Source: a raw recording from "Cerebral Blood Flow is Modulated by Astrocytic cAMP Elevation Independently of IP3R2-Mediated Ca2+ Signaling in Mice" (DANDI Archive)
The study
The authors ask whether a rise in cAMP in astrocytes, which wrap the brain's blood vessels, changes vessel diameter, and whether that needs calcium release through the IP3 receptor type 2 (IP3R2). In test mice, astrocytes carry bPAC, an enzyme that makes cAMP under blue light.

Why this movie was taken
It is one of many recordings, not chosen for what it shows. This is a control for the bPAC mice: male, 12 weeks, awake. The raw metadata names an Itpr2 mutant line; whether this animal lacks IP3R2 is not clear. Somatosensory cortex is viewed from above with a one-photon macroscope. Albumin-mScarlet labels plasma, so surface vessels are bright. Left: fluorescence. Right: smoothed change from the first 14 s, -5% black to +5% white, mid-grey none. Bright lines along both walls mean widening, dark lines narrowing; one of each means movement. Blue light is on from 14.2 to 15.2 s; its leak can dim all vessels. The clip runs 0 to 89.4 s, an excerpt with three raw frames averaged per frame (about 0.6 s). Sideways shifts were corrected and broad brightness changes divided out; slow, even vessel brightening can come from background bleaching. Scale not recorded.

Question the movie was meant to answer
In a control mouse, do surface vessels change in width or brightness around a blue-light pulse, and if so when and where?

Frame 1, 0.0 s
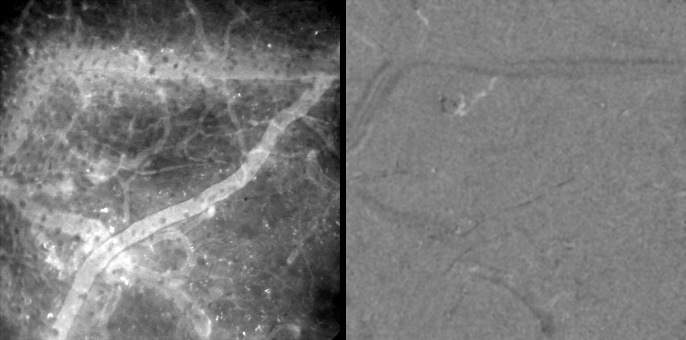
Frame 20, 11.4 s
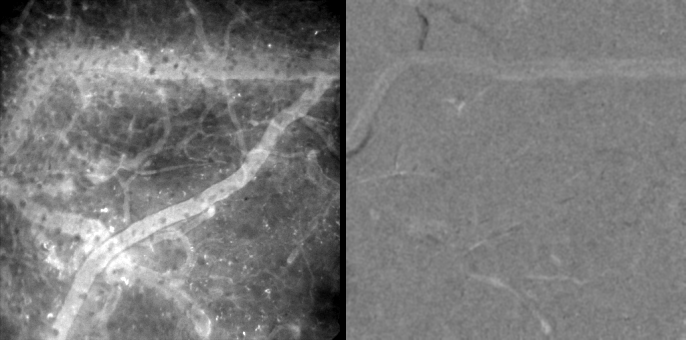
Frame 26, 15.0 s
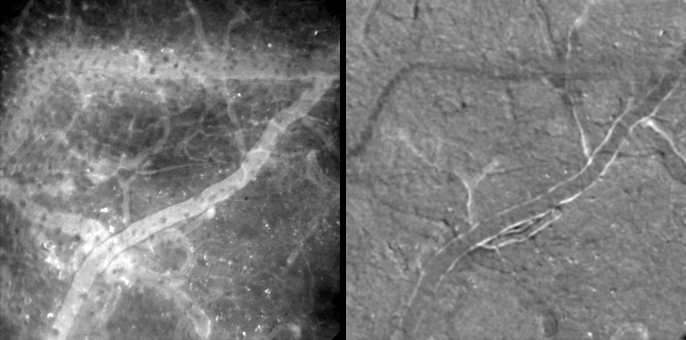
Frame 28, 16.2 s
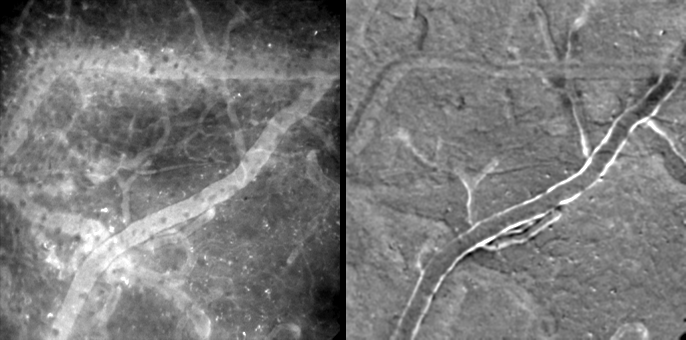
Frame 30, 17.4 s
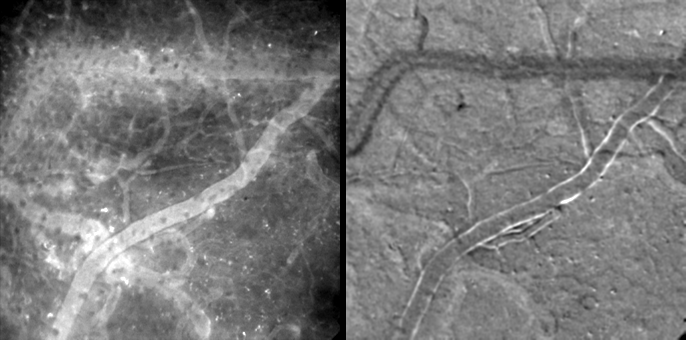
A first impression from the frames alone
One fixed microvascular site switches between dark and bright. The same small site is dark at 4.8-7.2 s, bright at 11.4-12.6 s, dark from 15.0 s, strongly dark and two-lobed at 19.2-25.2 s, weak at 30.6-37.8 s, dark again at 53.4-54.0 s and strong from about 76 s. The pre-light bright phase shows it can contain plasma, so a permanent shadow fits poorly. The hooked tributary begins beside it, and at 24.0 and 53.4-55.8 s the tributary is bright while the spot is dark. A diving venule or capillary that intermittently packs with red cells, or a recurrent stall with plasma skimming into the hooked branch, would fit. The strongest phase follows the pulse by a few seconds, but dark phases also occur before it.

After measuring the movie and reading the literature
Dark and bright patches creep across one spot
At one tiny spot in one film of a mouse's brain surface, dimming and brightening reach one end about three seconds before the other, which fits blood of uneven red-cell content creeping through a short vessel, although the cells themselves were not labelled.

What could not be tested comes first: no cell label, depth, scale or second film of this site exists here, and no fit was run of one moving pattern against two delayed sources. The claim therefore covers one site, in one animal, in one of six movies.

The first reader saw a small site inside the bend of the upper vein change between dark and bright, and proposed a vessel that intermittently packs with red cells or stalls, with plasma skimming into a hooked branch. The changes are real. The site dims by about 2.5% at 19-24 s, recovers near 35 and 72-74 s and dims again; none of about 4,000 random footprints did as much. In the fluorescence panel it is brighter than its ring even when 'dark', which fits a plasma-containing lumen better than a fixed shadow.

The stills hid an ordered delay. The upper lobe repeats the lower about 3 s later, in 3 of 3 time windows including the short one before the light, and after slow drift is removed. A space-time plot shows slanted dark and bright bands, at 2.9-4.0 pixels per second. Five of six comparison sites change with no delay. Measured shift and blur predict at most about 1.7 of the 14.4 grey levels lost, although shift and sharpness terms statistically fit half of the slow variance.

The best reading, at about 70%, is slow transport of unevenly mixed blood through a short segment. That dark patches are red-cell-rich is inferred. The delay rises as an S-curve, so two neighbouring vessels blurred by the optics and smoothing could imitate smooth travel; crawling white cells or a travelling diameter change also remain possible. A full stall is unlikely, since the delay persists throughout. Plasma skimming is not supported: the branch passes below the site, follows the vein and its side branches, and has no fast link to the spot. Light did not trigger the dark phase, which began a second before the pulse.

Elsewhere, 0 of 15 tested sites in five other movies had a comparable delay. A wider scan nevertheless scored up to 0.64 elsewhere against 0.68 here, apparently beside larger vessels, so uniqueness is not shown.

The source paper could not be found. The nearest paper opened shows red cells as dark gaps in this kind of plasma label and measures speed by the same two-point delay, but in fast capillaries. Slow skull-marrow flow and uneven red-cell distribution are also known. What is left is a modest new case of a known kind.

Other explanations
1. Two neighbouring or overlapping vessels at different depth, fed about 3 s apart and blurred together: for, the S-shaped lag and the one-photon projection; against, slanted edges of many durations. No moving-pattern versus two-source fit was run. About 8%.
2. Crawling white cells or a travelling diameter change: for, it would also translate; against, bright and dark bands alternate irregularly and no paired wall lines are seen. No label. About 10%.
3. Full stall or red-cell packing (first reader): for, dark phases of about 10 s; against, the 5-frame delay is present in all 3 windows. Brief slow-downs are not excluded. About 6%.
4. Focus, tilt or shift: for, R2 0.50 in-sample and r=0.62 with a remote region's shift; against, at most 1.7 of 14.4 grey levels predicted and a fixed delay absent at 5 of 6 sites. About 2%.
5. Plasma skimming into the hooked branch: for, the branch is sometimes bright while the spot is dark; against, no fast link and a positive slow correlation. About 2%.
6. Response to blue light: for, the deepest early dark phase follows the pulse; against, darkening starts 1 s before it and another dark patch enters at about 76 s. About 2%.

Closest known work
Nearest: PMC9606131 (opened): same kind of plasma label; in single brain capillaries red cells show as black areas in bright plasma, and speed comes from cross-correlating two points, the logic used here. Differs: two-photon, 1.1 and 5.2 mm/s. Left as new: only the slow passage of patches, over seconds, at one site in one-photon film through thinned skull.
PMC7156750 (opened): calvarial marrow sinusoids at 0.2 mm/s against about 2 mm/s in marrow arteries and arterioles; slow flow in skull is known. Differs: no patches followed; our scale is unknown, so speeds cannot be compared.
PMC6750893 (opened): uneven red-cell splitting makes red-cell density vary in mouse cortex. Differs: no single slow segment filmed.
PMC8962364 (opened): stalled segments defined by a sudden signal drop. Differs: here the pattern is delayed along the segment rather than simply lost.
PMC13249855 (opened): separates skull from brain vessels; different method and question.
PMC10487464 (opened): same preparation.

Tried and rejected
Shift and blur simulated on the baseline image: too small. Random-footprint null and shifted-series null for the delay: both rejected. Fast spot-to-branch coupling: absent. First transport scan scored vessel walls highly, so it was redone with amplitude limits and a low zero-lag requirement; both scans have high scores elsewhere. Tracing the path beyond the spot failed. A bright halo left of the spot grows to about +1.8% by 80 s, unexplained. rec_16130365 (245,198) is a bright/dark pair, the look of a drifting point.
Not run or not possible: fit of one moving pattern against two delayed sources; single raw frames; the rest of the recording; a second film of this site; cell label; depth; scale.
Processing: averaging three raw frames (0.6 s) limits timing but cannot make a 3 s one-way delay. Dividing out broad brightness affects both panels and is too coarse to produce two delayed lobes 8 px apart. Smoothing can turn two delayed points into a slanted band, so it could mimic smooth travel. Apparent slow motion from under-sampling needs a regular pattern; these patches are irregular and last seconds. The clip is raw frames 255-704 of 1600, so persistence outside it is unknown.

